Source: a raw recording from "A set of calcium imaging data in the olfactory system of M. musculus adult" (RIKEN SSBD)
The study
In vivo two-photon calcium imaging at several stages of the adult mouse olfactory system, comparing activity during nasal airflow (natural breathing, artificial sniffing or continuous flow) and during odors at several dilutions.

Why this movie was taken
It is one of many trials, not chosen for what it shows, and may be uneventful. A tracheotomized mouse gets artificial sniffing (one cycle per 0.6 s, inferred) and guaiacol 1:1000 (inferred from the label) for 12 s. Stimulus times are not recorded; onset near 55 s is inferred, so the end would be near 67 s. GCaMP3 reports calcium in mitral/tufted cells, probably dendrites in glomeruli (inferred). Both panels show the same 493 x 24 µm strip, 0.66 µm per pixel. Top: fluorescence in gray. Bottom: dF/F against the 48-53 s mean, blurred: black no change, red +30%, yellow +80%, white +150% or more, blue -25%, cyan -50%. 265 frames, 0.105 s apart, each a mean of 3 scans, covering 48.0-75.8 s of an 81 s recording. No motion or bleaching correction.

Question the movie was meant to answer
Does mitral/tufted cell calcium change during sniffing and odor exposure, and if so where, when and in which direction?

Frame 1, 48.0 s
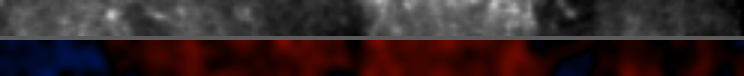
The strip probably crosses several glomeruli of the olfactory bulb, where mitral and tufted cells spread their apical dendritic tufts. In each glomerulus, sensory neurons expressing one odorant receptor release glutamate onto these tufts, while periglomerular and short-axon cells shape the response by inhibition. Depolarization and spikes let calcium into the dendrites, and GCaMP3 reports it with a lag, smoothing fast firing. The brightest patch, about 110 µm wide with abrupt edges, fits a single glomerulus, though resting brightness also depends on GCaMP3 expression and dendrite density.

Because a tracheotomy separates breathing from nasal flow, the experimenter controls the sniff. In other work, airflow alone can excite some sensory neurons mechanically, so guaiacol will probably act on a network already paced by air, raising calcium in some glomeruli and perhaps lowering it in others.

Before the inferred odor onset, the tufts are not uniformly at their baseline mean: calcium is modestly raised in the bright glomerulus and in parts of its dimmer neighbors, yet slightly lowered in the tissue at one end of the strip. That domain-like split suggests ongoing, glomerulus-specific activity, possibly one phase of a sniff cycle, but one frame cannot separate this from noise or slight tissue movement.

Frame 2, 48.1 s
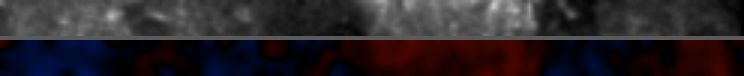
The bright glomerulus keeps most of its modestly raised calcium, slipping only from about 9% to 6-7% above its baseline mean, while the dimmer tissue around it loses its elevation. Its tufts stay above their mean across nearly the whole patch, up to the same borders, as expected if mitral and tufted dendrites sharing one receptor input rise and fall together. The end of the strip that was slightly low also stays low.

Between them, the dim neighbors drop from about 5-7% above baseline to around or just below it within 0.1 s. A whole domain averages out most photon noise, and the tissue slips by little more than 0.1 µm along the strip, so neither readily explains the drop, though axial movement remains possible. GCaMP3 signals have decayed in a little over 200 ms in heart cells (PMC4630588), so calcium leaving the dendrites could account for it. The neighbors may therefore be leaving an excited phase of a sniff-paced rhythm before the bright glomerulus does, but testing that needs at least a full 0.6 s cycle.

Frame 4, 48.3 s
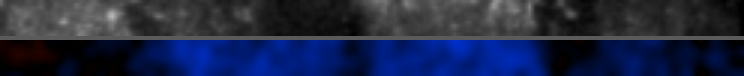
The bright glomerulus and its dimmer neighbors fall together, probably as the mitral and tufted tufts leave an excited phase of the paced sniff. The dim neighbors lead, already 7-8% low at 48.2 s and about 12% low now. The bright glomerulus, still 6-7% up at the start, slips just below its baseline mean and is then about 13-15% below it, all within 0.2 s. The tissue at the far end does not join in: it recovers from slightly low to about baseline.

Falling receptor input, perhaps with periglomerular inhibition, could let calcium decline at different sniff phases in different glomeruli. The fall is brisk for GCaMP3, so a slight axial movement remains possible. But the dark gap on the other side of the bright glomerulus stays within about 1% of its mean, and the landmarks barely shift along the strip, which favors a change in the tufts over a general dimming. Recurrence every 0.6 s would favor sniff pacing but would not exclude sniff-locked movement.

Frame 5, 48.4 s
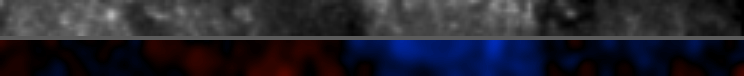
The bright glomerulus and its dimmer neighbors part ways. The neighbors rebound from about 12% below their baseline mean to about 3% above it within 0.1 s, while the bright glomerulus has only begun to recover, from 13-15% to about 8-10% below. A fresh burst of receptor input could raise dendritic calcium this quickly, so the neighbors may be entering their excited phase of the paced sniff while the bright glomerulus lags slightly behind.

The neighbors' excursion, down and back in about 0.3 s, is brief, and GCaMP3 would smooth it, so the underlying change in firing is probably sharper than it looks. The dark gap beyond the bright glomerulus stays flat, which gives no sign of a brightness change shared across the strip. The difference in timing stops at glomerular borders and is therefore a good candidate for glomerulus-specific activity, although uneven axial movement could still contribute.

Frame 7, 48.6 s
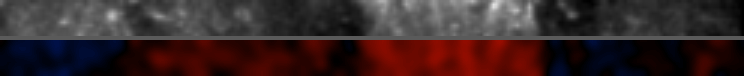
The mitral and tufted tufts of the bright glomerulus swing back into an excited phase, probably driven by the next paced sniff. Their calcium climbs from about 8-10% below the baseline mean to 9% above it within 0.1 s, then to about 15%, and the rise fills the glomerulus up to its borders. The dim neighbors brighten too but peak first, at about 12-15% above their mean, and are already subsiding while the bright glomerulus still gains. The far end of the strip beyond them slips to about 3% below baseline. Different receptor inputs, or local inhibition, could set these different phases.

The bright glomerulus was also raised about 0.6 s ago, so this return matches one sniff cycle and strengthens the pacing idea, though one repeat is thin evidence. Opposite changes in different domains argue against a uniform brightness change, and the dark gap beyond the bright glomerulus again stays at baseline, so shared out-of-focus light contributes little there. Sniff-locked axial movement still cannot be excluded.

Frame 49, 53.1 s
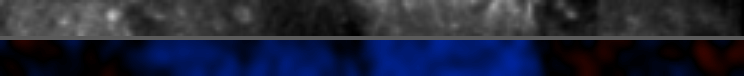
The bulb holds a steady, paced rhythm before the inferred odor onset, with no clear shift in its average state. The bright glomerulus swings about 13% and its dimmer neighbors about 10% either side of their means every 0.6 s, and the present low is simply the trough. Because the baseline averages over many sniffs, that trough does not show suppression below rest. The dim glomerulus across the gap follows weakly, by about 3%.

The order of phases also persists. The neighbors rise above their mean while the bright glomerulus is still low, and fall below it first, leading by a little under 0.1 s. The end beyond them swings by about 3% in nearly opposite phase. Different receptor inputs or local inhibition could set such stable timing; in other mice, tufted and mitral cells also prefer different sniff phases (PMC7378796). The neighbors' brief dip recurs with the cycle and is not a stray jolt. Sniff-locked axial movement would recur too, but sideways rocking stays near 0.1 µm and the dark gap scarcely swings, so calcium is probably most of the rhythm.

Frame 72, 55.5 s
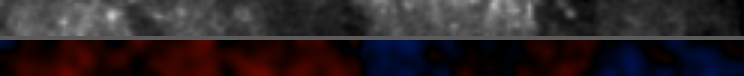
The bulb is still mainly following the paced airflow at the inferred odor onset, but the neighbors' latest return comes early. The bright glomerulus runs its usual swing, from about 15% below its mean at 54.9 s to 12-16% above at 55.3 s, then back to near baseline, so its mitral and tufted tufts show no clear odor response.

The dim neighbors led this cycle, peaking near 8% at 55.1-55.2 s and dipping about 5% at 55.4 s, yet by 55.5 s they are raised again by 5-7%, only 0.3-0.4 s after the previous peak instead of 0.6 s. The end beyond them is slightly raised, as it usually is when the bright glomerulus falls, so it is keeping its own phase. Early guaiacol-driven receptor input could advance the neighbors' firing by about half a cycle. The rise lies within the normal swing, and the dark gap also brightens by about 4%, so movement or a pressure change as odor flow switches could also explain it. The test is whether it outlasts the next cycles.

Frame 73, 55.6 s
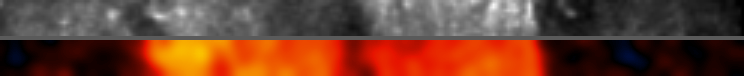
Guaiacol has probably reached the receptors feeding the bright glomerulus and its dim neighbors, whose mitral and tufted tufts now take up calcium together. Within 0.1 s the bright glomerulus goes from about baseline to roughly 33-42% above it, and the neighbors from about 6% to 43-58%, highest in a subregion about 40 µm wide. Both far exceed the usual sniff swing, and the bright glomerulus rises only 0.3 s after its last peak, half a cycle early. Strong sensory input could add glutamate and dendritic spiking outside the air-driven phase.

The rise stops sharply at glomerular borders: the seam between the domains brightens less, and the end beyond the neighbors, the dark gap and the tissue across it stay within a few percent of baseline. That favors glomerulus-specific calcium over movement or out-of-focus light. The neighbors' early return now looks more like the start of this response, while the end beyond them shows no odor-driven rise. Whether the response persists remains open.

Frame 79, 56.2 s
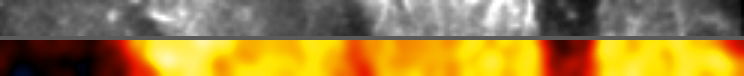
Guaiacol now drives a large, sustained response across most of the strip, and it recruits another glomerulus. The dim tissue beyond the dark gap, still at baseline at 55.6 s, climbs to about 37% within 0.1 s and nearly 90% by 55.9 s, then stays near that level; its slightly later start may reflect less sensitive receptors or slower excitation. Tissue at the opposite end stays near baseline, so the odor input is selective. The dark gap rises only about 15%, and its small bright body keeps its place, making movement an unlikely cause.

The domains also differ in time course. The bright glomerulus peaks near 80-90% at 55.8-55.9 s, falls to about 50-60% by 56.1 s and rises again, about one sniff after its rise at 55.6 s, so its tufts still follow airflow from an elevated level. The neighbors keep climbing through that trough and peak just when the bright glomerulus is lowest, at about 110% in their strongest subregion and 85% elsewhere, then begin to ease. Before odor they led by less than 0.1 s; guaiacol may be shifting their excited phase within the sniff.

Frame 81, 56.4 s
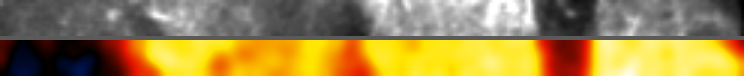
The bright glomerulus and the late-recruited glomerulus across the gap take up more calcium while the neighbors ease off, so paced sniffing still shapes the guaiacol response from an elevated level. Most of the bright glomerulus climbs from about 67% to 80-85% within 0.2 s, regaining its earlier peak about one sniff later. The late glomerulus reaches about 110%. The neighbors' strongest subregion has slipped from about 110% at 56.1 s to 90%, and the rest from 85% to 65-70%. They therefore still modulate, but they peaked about 0.3 s before the bright glomerulus, roughly half a cycle, instead of the small lead they had in plain air. Odor-driven firing at another sniff phase, or inhibition during the bright glomerulus's active phase, could cause this shift.

In the bright glomerulus, the part beside the gap rises in step with the rest but reaches a higher level, near 97-100%. Different dendrites, or two adjoining glomeruli, could explain this stronger response.

Tissue at the unresponsive end averages about baseline, with patches only 5-8% low. Lateral inhibition from the active glomeruli is possible, but this is too small to show odor suppression.

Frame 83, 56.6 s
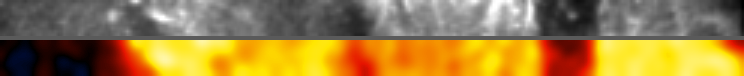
The bright glomerulus leaves its excited phase while the guaiacol response continues around it. Calcium in most of its mitral and tufted tufts slips from about 85% to 74%, then to 58% above baseline. This trough comes about one sniff after the last, supporting airflow pacing of receptor input on top of the odor drive. GCaMP3 decay could nearly account for the fall; the tissue also slips about 0.4 µm along the strip, so movement may add a little.

The part beside the gap falls in step but stays highest, near 72%, so it differs in response strength and not in timing.

The neighbors do the opposite: their strongest subregion edges up from 90% to 97% and the rest by a few percent as the bright glomerulus declines. This second cycle supports an odor-induced shift of about half a sniff in when their tufts are most active. The late-recruited glomerulus reaches about 113% at 56.5 s and is already down to 97%, slightly behind the bright glomerulus, so it too follows the sniff and shows no sign of a saturated plateau. The unresponsive end remains near baseline.

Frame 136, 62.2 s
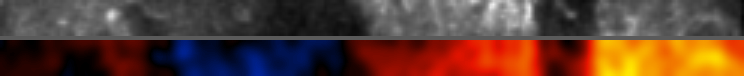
The guaiacol response has become strongly unequal: the dim neighbors, among the first and strongest responders, have lost theirs although odor should still be flowing. Their cycle-averaged calcium fell from about 80% above baseline at 56.3 s to about 15% by 58.4 s, reached baseline near 60 s and now lies about 6% below it. Their sniff swing has shrunk from about 10% to 3% either way and stays half a cycle out of step with the bright glomerulus. Because they sink no lower than their pre-odor troughs, lost air-driven excitation could suffice without inhibition below rest. Receptor neurons may have adapted or stopped spiking under strong drive; in other mice, habituation after 30 s of odor arises mainly in these neurons (PMC4585128). Presynaptic or lateral inhibition could also contribute.

The bright glomerulus still follows the sniff, between about 7% and 39% in its main part and 22% and 62% beside the gap. The late-recruited glomerulus has waned to about 45-69%, still with a clear swing that peaks about 0.1 s later, so later recruitment went with a more lasting response. The unresponsive end keeps its weak opposite swing around baseline. Glomerular selectivity and a drift of only about 0.6 µm along the strip argue against bleaching or movement as the main cause.

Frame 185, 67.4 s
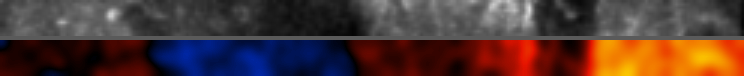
The odor-driven excitation keeps waning unevenly, with no abrupt change yet at the inferred odor offset, though odor clearance and GCaMP3 decay would delay one. The bright glomerulus keeps a sniff swing of about 25-30%, but from a lower level: its main part now runs from around baseline to 22-25% above it, and the part beside the gap still peaks highest, near 40%. Airflow drive therefore persists as the odor component shrinks, probably through receptor adaptation or growing inhibition. The late-recruited glomerulus declines least in proportion, to about 45-65%, and still dips about 0.1 s after the bright glomerulus's trough.

The neighbors stay about 7-14% below baseline all cycle, slightly deeper than before, with a residual swing of only 2% either way. That is close to their pre-odor troughs, so lost air-driven excitation may suffice without active inhibition below rest. Because their swing has collapsed while the bright glomerulus's persists, sniff-locked movement is unlikely to have caused most of their earlier rhythm. The unresponsive end still swings in opposite phase, now by about 6% either way around a slightly raised mean.

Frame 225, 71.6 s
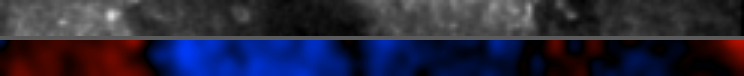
Guaiacol's excitation has ended, most clearly in the late-recruited glomerulus, whose tufts fall from about 55% above baseline at 67.4 s to about 20% by 67.9 s and under 10% by 68.5 s. They are now within a few percent of baseline through a whole sniff cycle. That loss far outpaces its slow waning during odor, so stimulus removal near the inferred 67 s is more likely than continued adaptation.

The bright glomerulus has returned to an air-paced swing close to its pre-odor mean, from about 14% below to 4% above in its main part and to about 12% above beside the gap, slightly smaller than before odor.

The neighbors have not recovered. They sank further after the odor ended, to about 15-16% below baseline, and from about 68 to 71 s their sniff swing was practically absent; only a first small rise, to 11-13% below, appears at 71.2 s. Since sniff-driven excitation survived next door, their suppression is probably local, through lasting receptor adaptation or presynaptic inhibition. It now slightly exceeds their pre-odor troughs, so inhibition below rest is possible but unproven. The unresponsive end remains in opposite phase, about 8-10% above baseline on average, which argues against general bleaching.

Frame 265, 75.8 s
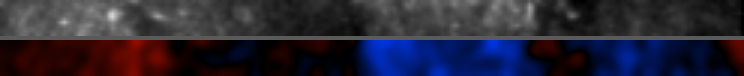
The neighbors' suppression has lifted: their mitral and tufted tufts respond to each sniff again, after lying 15-16% below baseline with almost no swing. Their peaks grow sniff by sniff from about 72 s, passing baseline near 73 s and reaching roughly 24-32% at 75.5 s, while their troughs rise to within a few percent of baseline. The swing is at least as large as before odor and around a higher mean. They again peak about 0.1 s before the bright glomerulus, so the original air-driven timing has returned in place of the half-cycle shift seen during odor. Gradual recovery several seconds after the inferred offset fits receptor neurons leaving adaptation or presynaptic inhibition fading, with a possible rebound.

The bright glomerulus still follows airflow, but lower, from about 22% below its pre-odor mean to near baseline. The late-recruited glomerulus now stays about 7-10% below baseline all cycle, possibly because of after-inhibition or lost tonic input. Bleaching or a slight focal shift could add to both declines. A small elongated structure among the neighbors brightens along with their renewed calcium; it was already present before odor. The unresponsive end keeps its weak opposite swing.

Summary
Mitral and tufted tufts pool receptor input within glomeruli, and here paced airflow drives them before any odor. From 48 to about 55.5 s, calcium in the bright glomerulus and its dim neighbors swings roughly 10-15% either way every 0.6 s, with the neighbors leading by a little under 0.1 s. Guaiacol probably arrives just before 55.6 s, when both domains rise beyond this rhythm. The glomerulus across the gap joins at about 55.7 s and peaks near 110%. During odor the neighbors' swing moves about half a cycle out of step with the bright glomerulus.

The responses then diverge. The neighbors decline from about 57 s, reach baseline near 60 s and keep only a 2-3% swing, while the bright glomerulus keeps swinging from a shrinking elevation. The late glomerulus wanes slowly, still following the sniff, then drops steeply from about 67.5 s to under 10% by 68.5 s. The neighbors lie flat at about 15% below baseline from 68 to 71 s, then regain their sniff response, with its original timing, between about 72 and 75.8 s. Adaptation, presynaptic inhibition or both could explain their silence.

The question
The movie answers this partly: the odor changes are clear, their mechanism is not. Sniffing modulates calcium in both directions around its mean (48.0-55.4 s), although without an airflow-free period I cannot measure its total effect. Sideways movement at the sniff rate is only about 0.1 µm and the dark gap scarcely swings, so movement is probably a minor part, but axial movement was not measured. Odor raises calcium in the bright glomerulus and its neighbors at 55.6 s and in the late glomerulus from 55.7 s, while one end stays near baseline. The neighbors then fall below baseline (from about 60 s to 73 s). The late glomerulus's drop at 67.5 s supports the inferred offset. Final declines at 75.8 s could include bleaching or focal drift. Stimulus times were not recorded, but three other guaiacol trials of this field show the same sequence, with the neighbors losing their response one to two seconds sooner.

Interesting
1. The neighbors first shift their sniff phase by about half a cycle, then lose odor and air responses, then recover the air response with its old timing. Their receptor neurons may adapt or enter depolarization block when odor is strongest in each sniff, or their terminals may be inhibited. I am confident of the shift and the loss, unsure of their cause. Imaging receptor terminals at several guaiacol dilutions, with and without GABA-B blockade, would help separate these causes.

2. The late glomerulus swings by only about 3% with air, yet by about 13% early in the odor and 9% later, and it has the most lasting response. Odor carried by each sniff probably drives it far more than air does. Air sensitivity and odor adaptation may differ between receptor types, but a general link is speculative with so few glomeruli. Many glomeruli could be compared using air alone and concentrations matched for response strength.

3. The bright glomerulus responds most strongly and persistently beside the gap, in step with the rest of it. It may contain two adjoining glomeruli, or dendrites with different inputs or inhibition. I am fairly sure of the difference in size. Repeated trials with a structural label and sparse labeling of single mitral or tufted cells would test this.

